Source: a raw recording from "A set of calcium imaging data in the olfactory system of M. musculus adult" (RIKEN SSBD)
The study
In vivo two-photon GCaMP imaging of the adult mouse olfactory system (sensory neuron cell bodies, their axon terminals in glomeruli, mitral/tufted cells), comparing activity during nasal airflow and during odors at several dilutions.

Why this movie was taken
It is one recording of an odor series, a cinnamaldehyde trial (1:1000, inferred from the file name) in a living, tracheotomized mouse. GCaMP3 (brighter when calcium rises) is in mitral/tufted cells of the olfactory bulb; that these are dendrites in glomeruli is inferred. Artificial sniffing, one cycle per 0.6 s (inferred). Both panels show the same 509 x 509 µm field, 1.99 µm per pixel. Left: fluorescence in gray, lightly smoothed. Right: dF/F against the mean of 48-53 s, 4 µm blur; black no change, red +30%, yellow +80%, white +150% or more, blue -25%, cyan -50%. 88 frames, 0.429 s apart, 39.9 to 77.3 s of an 81 s recording. Odor times are not recorded; onset at about 55 s is inferred from other sampled trials, offset unknown. Limits: 3-frame running mean, no motion or bleaching correction, detector offset not subtracted; too slow to resolve sniffs, and flicker or banding may be aliasing.

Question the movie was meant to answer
Does calcium signal in the mitral/tufted layer change during the trial, and if so where, when and in which direction?

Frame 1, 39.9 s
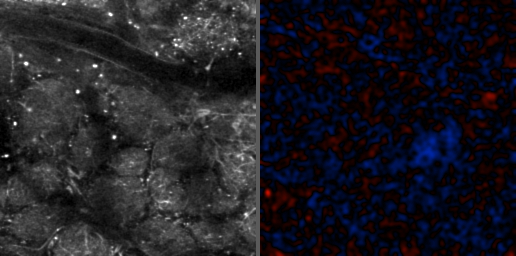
Mitral and tufted cells, the output neurons of the olfactory bulb, each send a primary dendrite into one glomerulus, where it branches into a tuft. Sensory axons sharing one odorant receptor release glutamate onto that tuft, while periglomerular and short-axon cells shape or suppress the response. GCaMP3 therefore reports calcium entering the dendrites through synaptic receptors and voltage-gated channels, an indirect measure of glomerular output.

The rounded territories of fine, textured signal are probably such glomeruli, packed side by side with thin dendritic processes around several of them. A broad unlabelled band crossing the field is most likely a surface blood vessel, which excludes the indicator. Resting brightness probably reflects how many labelled dendrites lie in focus as much as activity.

The trial asks which glomeruli cinnamaldehyde excites, which it suppresses and which it leaves alone, on top of activity that the artificial airflow itself can drive.

Odor is not expected yet, and most of the field differs from the reference only by noise. One large, dim glomerulus right of centre is the exception: its calcium signal is modestly lower than it will average at 48–53 s. Its input may fluctuate slowly or follow airflow, though a small focus shift could also contribute. The reference is thus not a fully silent state for this glomerulus.

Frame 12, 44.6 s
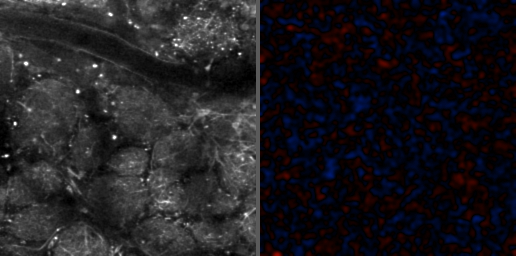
The mitral and tufted dendrites settle at a steady baseline with no lasting response, as expected before odor, but some glomeruli appear to follow the airflow. The dim glomerulus right of centre had lost most of its calcium deficit by 40.8 s, dipped faintly again near 41.6, 43.1 and 44.6 s, and is now close to its reference level. That spacing of about 1.5 s is the beat expected when a 0.6 s sniff is sampled every 0.43 s, and the dips fall at the same moments in a second trial of this odor. Sniff-locked sensory drive therefore fits better than the slow fluctuation suggested earlier or a chance focus shift.

Between 40.8 and 43.8 s, dendrites in the lower and right-hand glomeruli show weak rises of about 3–6% that come and go and have largely faded by 44.6 s. Airflow-driven input could do this, since sensory axons respond to airflow in roughly half of glomeruli (PMC13116878). So this baseline carries small airflow-linked activity, shrunk by frame averaging, and an odor response must exceed it and persist within particular glomeruli.

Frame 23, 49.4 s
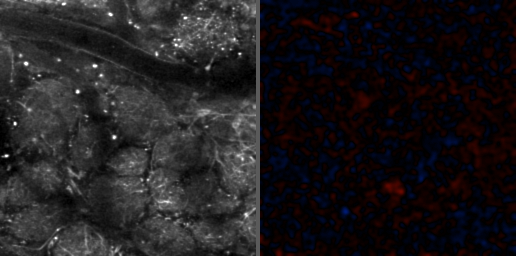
The mitral and tufted dendrites are still at baseline, with weak, brief calcium fluctuations and no sustained response. The dim, oval, right-hand and several lower glomeruli keep rising and falling together by a few percent, with crests near 45.5, 46.8 and 48.3 s and slightly low signal in the lower glomeruli at 47.6 s. This keeps the 1.5 s beat of an undersampled sniff. The beat is strong in some glomeruli, nearly absent from adjacent ones such as the large glomerulus below the oval one, and missing from the bright cells beyond the vessel. Airflow-driven input to particular glomeruli therefore explains it better than tissue movement, although its diffuse component blurs their borders.

At 48.5 s the oval glomerulus and two along the lower edge rise faintly, then fade by 49.4 s, when a compact patch brightens within the large glomerulus. That patch was slightly low at 46.3–46.8 s, so its dendrites may be receiving intermittent input, perhaps from local circuits, though one brief patch could be noise. Since 48–53 s defines the reference, these fluctuations are part of the zero level against which odor will be judged.

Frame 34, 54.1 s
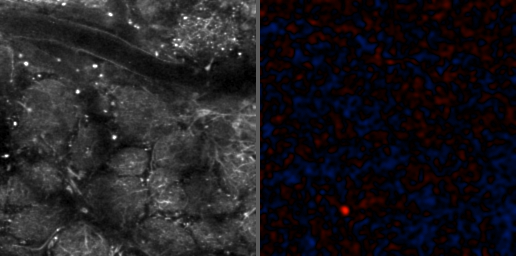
The mitral and tufted dendrites remain near baseline, but one small structure between glomeruli now brightens on its own. It lies in the unlabelled gap left of the large glomerulus below the oval one. It was slightly low at 49.4–50.2 s, rose faintly by 51.9 s, and has stayed clearly bright from 52.4 through 54.1 s, about 30% above reference at most. Its roughly 10 µm size and position suggest the cell body of an external tufted cell, or a dendrite crossing focus, probably firing in intermittent bursts. Neighbouring glomeruli do not rise with it and odor is not yet expected, so this is unlikely to be an odor response; a small local movement into focus would look similar. Its early deficit arises partly because the reference includes its rise.

The compact patch in the large glomerulus faded by 50.2 s, favouring a brief event or noise. A weak rise at lower right at 50.2 s became a broad dip by 51.9–52.4 s, then partly recovered, a change of a few percent within the baseline range.

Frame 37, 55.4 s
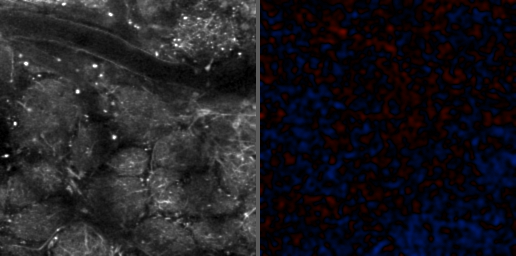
The lone structure between glomeruli ends its calcium event, while the mitral and tufted dendrites show no odor response yet. Its signal is still clear at 54.1 s, weakens at 54.5 and 54.9 s, and is lost in the background by 55.4 s. The whole episode lasted about 3 s, so it was probably a burst of spontaneous firing, with calcium then pumped out. Neighbouring structures keep their positions, which makes tissue movement less likely, though a tiny local focus shift remains possible. The fade is also stretched by frame averaging, so it does not measure clearance speed.

The brightly labelled glomerulus at the lower edge rises faintly at 54.5–54.9 s and has lost that rise by 55.4 s. Weak dips then cover the lower-right glomeruli, no larger than earlier baseline flicker, so they are not evidence of suppression. If odor began near 55 s, it may not yet have reached the receptors or driven detectable calcium.

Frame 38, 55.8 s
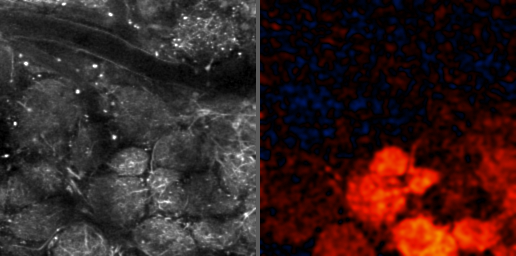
A subset of glomeruli now responds together, and the onset, close to the expected odor time, makes cinnamaldehyde the likely cause. Calcium climbs roughly 30–40% in the mitral and tufted dendrites of the oval central glomerulus, the large one below it, the small one beside them and two along the lower edge. These rises are many times the airflow-linked baseline swings and stop at glomerular borders, as expected if sensory axons sharing a receptor release glutamate onto each tuft, depolarizing it and opening calcium channels.

The brightly labelled lower-edge glomerulus and the right-hand ones rise less, by about 15%, through weaker input, stronger local inhibition or out-of-focus signal. A thin process beside the oval glomerulus also brightens, probably a dendrite carrying the excitation. The dim glomerulus to the right barely changes, and those farther up stay near baseline; their faint dips are not clear suppression.

Each frame averages three scans and the previous one was still flat, so the calcium probably entered only during the newest scan, shortly before 56.2 s, and the true first step was about three times larger.

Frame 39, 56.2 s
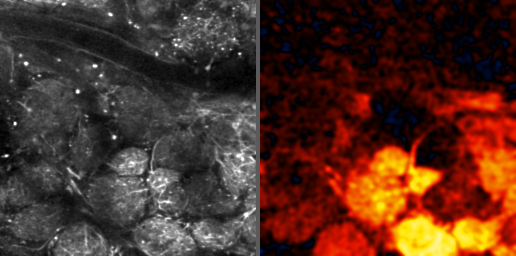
The cinnamaldehyde-linked response strengthens and recruits more dendrites. Calcium in the mitral and tufted tufts of the oval, large, small and two lower-edge glomeruli reaches roughly 60–90% above reference, about double its level one frame ago. The two steps are nearly equal, as frame averaging would make of one abrupt rise, so most of the calcium probably entered within a sniff or so of odor arrival and is now being sustained by continuing glutamate release and dendritic spiking.

The right-hand glomerulus climbs to about 45%, so its earlier weakness was partly a slightly later or slower rise, perhaps from lower receptor affinity. The curved process leaving the small glomerulus now brightens farther along its length, as do short fibres left of the large glomerulus and a bundle at upper right. These are probably tufted-cell dendrites carrying excitation beyond the tufts.

The dim glomerulus beside the oval one stays near baseline despite active neighbours, which argues against general brightening or scattered light. The faint dips farther up largely disappear, further weakening suppression as their explanation.

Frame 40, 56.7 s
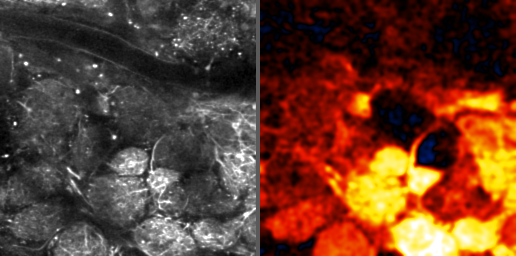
The cinnamaldehyde-linked response now pairs stronger excitation with probable suppression in a neighbouring glomerulus. Calcium in the mitral and tufted tufts of the oval, large and small glomeruli reaches roughly 90–125% above reference, and the strongest lower-edge glomerulus approaches 150% in places. This third, similar step completes what averaging would make of one abrupt rise, so it need not mean that drive is still growing. The right-hand glomerulus continues to catch up, and one at lower left joins weakly.

The dim glomerulus beside the oval one falls below reference, by about 5–10% on its left side, while tissue around it brightens and would, if anything, mask the loss. Short-axon or periglomerular interneurons recruited by active glomeruli could inhibit its dendrites or their sensory input, or the odor could reduce its airflow-driven sensory input. It also dipped before odor, so this needs to persist. The glomerulus farther up and left shows only faint, uncertain lows.

At that glomerulus's left edge, a compact structure climbs to about 70%, with a thin process brightening beside it: probably a tufted-cell dendrite or small tuft. The weak rise across the left side may be neuropil activity or out-of-focus light.

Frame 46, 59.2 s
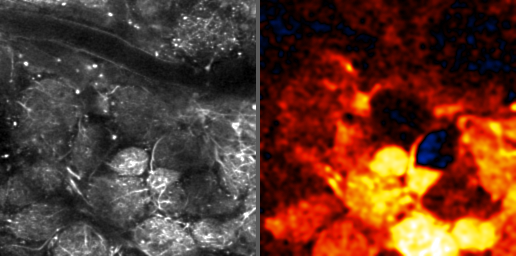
The cinnamaldehyde-linked response passes its peak everywhere but declines at different rates, while suppression of the dim glomerulus persists and spreads. The small glomerulus peaks at about 57.1 s and the oval, large and strong lower-edge ones by 57.5 s. By 59.2 s the right-hand glomerulus has lost about a third of its peak and the small and large ones about a quarter, but the oval (now near 100%) and the strongest lower-edge one (about 120%) only 10–15%. Receptor adaptation, transmitter depletion or local inhibition may therefore curb excitation unequally.

The upper-right fibre bundle fades most, by nearly half. Its dendrites may belong to more transiently driven tufted cells, although a local focus shift could contribute. A forked process between the small and large glomeruli does the reverse, climbing until about 59 s, well after the tufts beside it; it is probably a separate, more slowly driven dendrite or tufted cell.

The dim glomerulus is low across most of its area by 58.0 s, by about 5% overall and 10% on its left, and stays so longer than its baseline dips. Sustained interneuron inhibition or reduced sensory drive could remove airflow-driven calcium entry. The glomerulus up and left still shows no convincing suppression.

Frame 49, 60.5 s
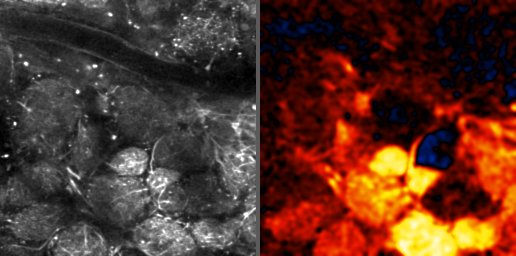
The cinnamaldehyde-linked response narrows: weakly or transiently driven mitral and tufted dendrites lose calcium, while the strongest glomeruli lose less. The oval and small glomeruli stay near 95% above reference and the two strong lower-edge ones remain near 90–105% after a modest decline. The large glomerulus slips to about 60%, and the right-hand and lower-left ones also weaken. Where drive is modest, receptor adaptation or local inhibition may let calcium clearance overtake entry. The compact structure at the edge of the glomerulus up and left also fades, whereas the spindle-shaped territory below it stays active.

The dim glomerulus remains about 5% below reference overall and 10% on its left, and its low zone extends slightly toward its right side. Sustained interneuron inhibition or reduced sensory drive still fits, but the surrounding diffuse signal also falls, so loss of out-of-focus light could explain the extension. The glomerulus up and left averages no change; the faint low patch inside it is a few percent at most and is not evidence of suppression.

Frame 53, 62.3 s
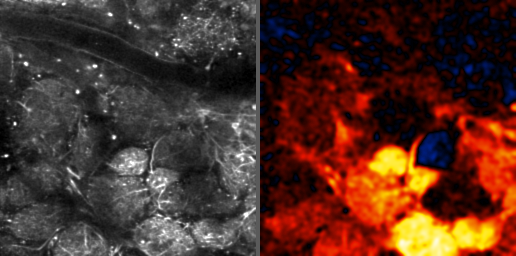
The cinnamaldehyde-linked response declines slowly and unevenly, while suppression now reaches more of the dim glomerulus. Calcium in the large glomerulus eases to about 50% above reference, and the lower-left glomerulus, the compact structure near the glomerulus up and left, and a fine arching fibre beside the spindle-shaped territory also weaken. The oval and strong lower-edge tufts lose little. Such gradual decline fits receptor adaptation or inhibition trimming continued input; it does not show that odor has ended.

The dim glomerulus becomes more uniformly low, about 7% below reference and roughly 10% on its left, with the low zone reaching its right border. A neighbouring glomerulus just below it stays slightly above baseline, so a general loss of diffuse light explains this poorly. Sustained interneuron inhibition reaching most of its dendrites would fit, and so would reduced sensory input; in other recordings, suppression of mitral and tufted calcium was nearly always matched by a drop in glutamate release onto the same tufts (PMC8059884).

The glomerulus up and left stays at baseline.

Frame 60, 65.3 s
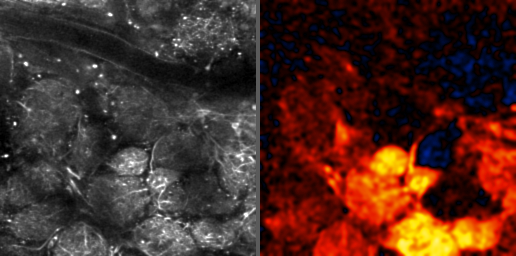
The cinnamaldehyde-linked response keeps waning slowly, so driven mitral and tufted dendrites still receive enough excitation to hold calcium well above rest about 9–10 s after onset. The oval and strong lower-edge tufts lose about a fifth over this interval, to roughly 70% above reference, while the large glomerulus, the spindle-shaped territory and the fibres left of the large glomerulus lose about a tenth or less. This fits adaptation under continued input, and gives no sign that odor has ended. Small crests about every 1.5 s ride on the decline, so the response remains paced by the sniffs, though they are undersampled.

The lower-left glomerulus behaves differently: its calcium rises at 62.7–63.5 s, then drops by 64.0 s and stays weak. The glomerulus just above it dips slightly at 62.7 s, but both are raised at 63.5 s, so they do not consistently oppose each other and mutual inhibition is not shown. The lower-left weakening noted earlier was therefore not a steady decline.

The dim glomerulus stays about 5% low despite slight internal patchiness, supporting sustained suppression. Lows in the glomerulus up and left flicker again without persisting.

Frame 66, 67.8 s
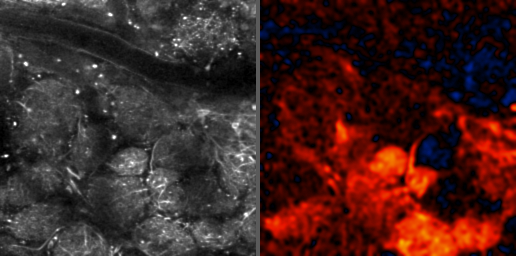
The strongest mitral and tufted dendrites abruptly leave their slow decline, the first sign that odor drive may be ending. The oval and strong lower-edge tufts are still near 65–75% above reference at 66.6–67.0 s, with a small crest at 66.6 s, then fall together: by 67.8 s the oval drops to about 45% and the strong lower-edge ones to about 40%. The small and large glomeruli and the brightly labelled lower-edge one also weaken. Such synchrony across differently driven glomeruli fits a loss of shared sensory input, with calcium clearance overtaking entry, better than slow adaptation in each. Odor offset is unrecorded, however, and a low sniff phase could contribute, so the drop must persist.

The lower-left glomerulus does the opposite, rising from 67.0 s as its neighbour along the edge weakens. Release from inhibition is possible, but it fluctuated similarly before and began rising before the main fall.

The dim glomerulus stays about 4–6% low, though its low zone becomes slightly smaller and patchier, so suppression has not clearly ended with the excitation.

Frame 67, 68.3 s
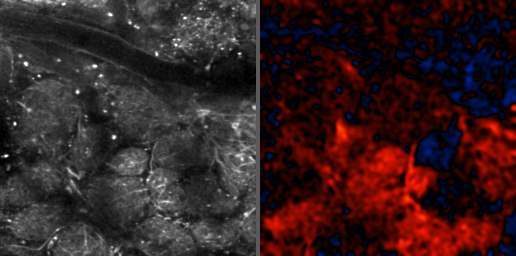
The cinnamaldehyde-linked excitation keeps collapsing, which makes a loss of shared sensory drive more likely than a low sniff phase. Calcium in the mitral and tufted tufts of the oval, small and strong lower-edge glomeruli falls to roughly 20–25% above reference, a larger drop than any earlier fluctuation. The large glomerulus, already weaker, loses less, so strongly and modestly driven tufts now look alike. With glutamate release reduced, pumps and exchangers probably clear calcium faster than it enters; frame averaging stretches the fall, so its speed is not a clearance rate. The spindle-shaped territory and the process beside the small glomerulus stay active, the latter turning slightly upward at its fork, so it may still be receiving input or firing.

The dim glomerulus is again low across most of its area, about 5% below reference, so its shrinkage one frame ago was not the start of recovery. Its suppression is outlasting the peak excitation around it, as slowly decaying interneuron inhibition or slowly returning sensory drive could do. Patchy lows in the glomerulus just below it are too faint to call suppression.

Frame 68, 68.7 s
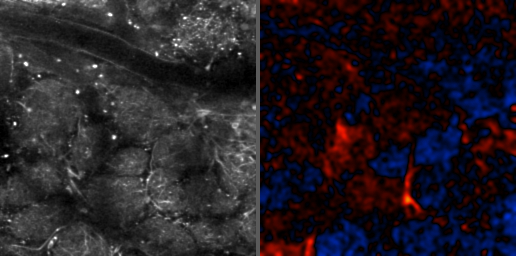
The strongly driven mitral and tufted tufts now fall below their pre-odor level, so excitation has ended there and given way to an undershoot. The oval glomerulus drops from about 25% above reference to roughly 6% below it, and the strong and brightly labelled lower-edge ones also go slightly low. Clearance alone should return calcium only to baseline; an undershoot suggests loss of tonic, perhaps airflow-driven, entry through lingering interneuron inhibition, adapted sensory neurons or afterhyperpolarization. The large glomerulus and spindle-shaped territory remain weakly raised, so bleaching or uniform dimming fits poorly, but the undershoot must persist beyond one frame.

The forked process along the small glomerulus does the opposite: its fork has been rising since 67.8 s and now stands about 45–55% above reference while the tuft beside it falls slightly below baseline. Slow clearance cannot raise calcium, so a thick dendrite or tufted-cell body is probably firing on its own as neighbouring excitation ends, perhaps released from inhibition. The dim glomerulus remains suppressed, about 8% low and more evenly than before.

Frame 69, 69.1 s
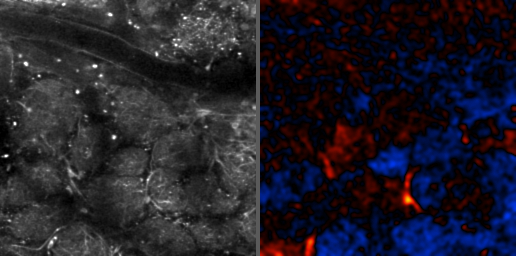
The undershoot after odor-driven excitation persists and deepens in the oval glomerulus, where mitral and tufted dendrites now sit about 13% below reference. The strong lower-edge tufts are similarly low. Because averaging makes neighbouring frames share data, the deepening is better evidence than persistence alone. The undershoot is deepest in glomeruli that carried the airflow beat before odor, such as the oval and lower-edge ones, and absent from the large one, which was strongly excited but barely followed airflow. Loss of airflow-driven input therefore fits well, through adapted sensory neurons or lingering inhibition, and the weakly raised spindle-shaped territory still argues against general dimming.

The forked process by the small glomerulus keeps rising: its fork climbs to about 70%, while its thin extension between the oval and dim glomeruli fades. This strengthens continued calcium entry, probably from firing of a tufted cell, though a small focus shift could contribute. Short fibres left of the large glomerulus and beside the lower-left one also stay active.

The dim glomerulus is slightly less suppressed, possibly the start of recovery, but its earlier lows flickered similarly.

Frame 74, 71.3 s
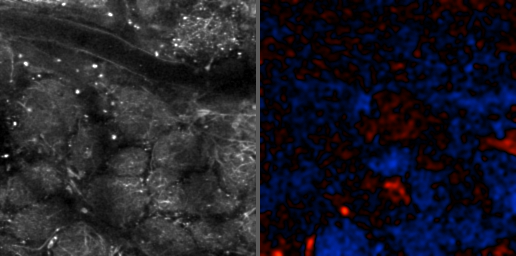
The mitral and tufted dendrites are leaving the post-odor undershoot at different rates, and local activity reappears in a few places. The dim glomerulus, suppressed since about 56.7 s, returns to reference by 70.9–71.3 s, so the easing seen at 69.1 s was probably the start of recovery as inhibition wanes or tonic input returns. The oval glomerulus stays about 13% low until 70.4 s, then recovers only partly, while the brightly labelled lower-edge one remains about 10% low.

The forked process peaks near 69.6 s and is nearly lost by 71.3 s, dimming in raw fluorescence too, as if its late firing stopped and calcium was cleared. A compact patch in the adjacent large glomerulus outlasts it, perhaps dendrites receiving renewed local or airflow-driven input. The spindle-shaped territory falls to baseline, while the glomerulus up and left stays weakly raised, by about 4%, as it has since the excitation collapsed, possibly by rebound or disinhibition.

A small structure left of the large glomerulus brightens from about 69.1 s. It is probably the one active before odor. It could be bursting spontaneously, but it also becomes active just after the collapse in a second trial, so odor offset may trigger this event.

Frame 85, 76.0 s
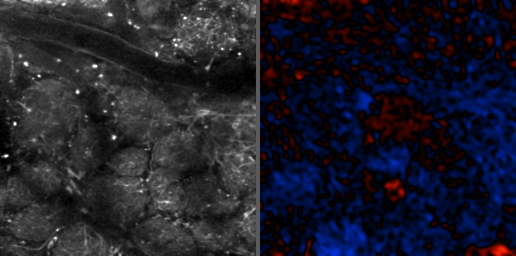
The mitral and tufted dendrites remain out of balance after the odor response. The oval and brightly labelled lower-edge glomeruli stay about 10% below reference, so recovery is slow, more than 7 s after excitation collapsed. Their 1.5 s airflow beat is also weaker than before odor, which fits reduced airflow-driven input; adapted sensory neurons or lasting inhibition could cause it. In other mice, responses lost after 30 s of odor could still be driven from the olfactory nerve, pointing to adaptation in the sensory neurons (PMC4585128). The right-hand side also becomes diffusely low, by about 7%. Bright cells beyond the vessel keep their level, so bleaching is unlikely, but focus drift may contribute.

The formerly suppressed dim glomerulus does the opposite: it averages a few percent above reference from about 72.1 to 74.3 s, then falls back toward it, still beating with the sniffs. Its upper-left neighbour stays raised throughout. Rebound or disinhibition fits, perhaps as interneurons driven by the now quiet glomeruli fall silent.

The small structure left of the large glomerulus stays bright through 74.3 s, then loses its signal by 76.0 s, an event longer than the one before odor. The patch within the large glomerulus persists, suggesting continued calcium entry into a few dendrites. The right-edge fibre fades while a structure in the lower-right corner strengthens, so late activity is local rather than shared.

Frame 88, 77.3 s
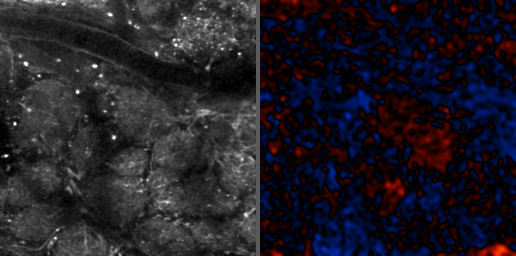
The mitral and tufted dendrites are still recovering from the post-odor undershoot as the movie ends. The oval glomerulus is about 8% low at 76.4 s and reaches roughly reference at 77.3 s, and the brightly labelled lower-edge glomerulus goes from about 12% to 6% low. The dim and right-hand glomeruli rise at the same moment, and the airflow beat peaks there, so much of this final step is probably a shared sniff phase on top of slow recovery as inhibition wanes or tonic input returns. A single end frame cannot show that recovery is complete.

The dim glomerulus climbs again from 76.9 s to about 8% above reference, filling its territory. Its mean since 72 s is only a few percent above reference, so fluctuating airflow-driven input, perhaps slightly released from inhibition, explains the rise better than a large rebound. The patch in the large glomerulus persists and extends downward, so some of its dendrites remain active.

Overall, the trial shows glomerulus-specific excitation from about 56 to 68 s, weak sustained suppression of one neighbour, and uneven recovery.

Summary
Mitral and tufted dendrites collect sensory input in individual glomeruli while local interneurons shape it; GCaMP3 reports their calcium. From 39.9 to 55.4 s these dendrites showed one isolated event of about 3 s and fluctuations of a few percent. In particular glomeruli, most strongly the dim one, these recurred every 1.5 s, as an undersampled 0.6 s sniff would. Shortly before 56.2 s calcium jumped together in the oval, large, small and two lower-edge glomeruli, stopping at their borders; averaging spreads this step over 55.8–56.7 s. At 57–57.5 s these tufts stood about 95–135% above reference. From 56.7 s the dim glomerulus beside them fell, by about 5% overall and 10–15% in places, through interneuron inhibition or reduced airflow-driven input. Excitation waned unequally: by 66–67 s the oval and strong lower-edge tufts had lost about 40–50% of their peak, the large one over half and the right-hand one two thirds. It collapsed from 67.4 to 68.7 s, probably because odor drive ended, and several tufts undershot reference by about 10–13%. The dim glomerulus recovered by about 71 s and then averaged slightly above reference. The oval and brightly labelled lower-edge tufts stayed about 10% low until the final second, when both rose.

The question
Yes, calcium changes in both directions, but the movie answers only partly whether cinnamaldehyde is the cause. Excitation begins close to 56 s in the lower and central glomeruli, is strong at 60.5 s and has ended in the strongly driven ones by 68.7 s, about 12 s in all. The dim glomerulus is weakly suppressed at 60.5 and 68.7 s and raised at 77.3 s. It fluctuates with airflow at baseline, but the decrease outlasts those swings by about 14 s. Glomeruli farther up respond weakly or inconsistently. A second cinnamaldehyde trial of the same field gives nearly the same map, suppression and 12 s duration, starting and ending about 0.6 s earlier, so a timed stimulus is likely. Odor times are unrecorded, there is no blank, and sniffs are unresolved, so odor identity, latency and offset remain inferred.

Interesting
1. The dim glomerulus, the one most clearly following airflow at baseline, is suppressed amid excited neighbours. This could be lateral inhibition or a loss of airflow-driven sensory input; elsewhere, such suppression usually accompanies reduced glutamate release (PMC8059884). I am confident in the decrease, which repeats, but not in its cause, and least in a rebound. Image sensory terminals and glutamate there, and repeat with local GABA-receptor blockers.

2. Glomeruli that followed airflow before odor undershoot most afterwards, whereas the large one was strongly excited but does not. Their airflow beat also weakens. Adapted sensory neurons or lingering inhibition could reduce airflow-driven input. I am moderately confident, since focus drift is uncorrected. Compare blank trials, and image glutamate release and dendritic calcium with and without airflow, fast enough to resolve sniffs.

3. The forked process beside the small glomerulus turns upward at 68.3 s as its neighbours collapse, peaks at about 75% near 69.6 s and is nearly lost by 71.3 s, as it does in the second trial. It could be an external tufted cell firing at odor offset, or a dendrite serving another glomerulus. I am confident in the event, unsure of the cell. Trace it in a z-stack and record from it electrically during repeats.

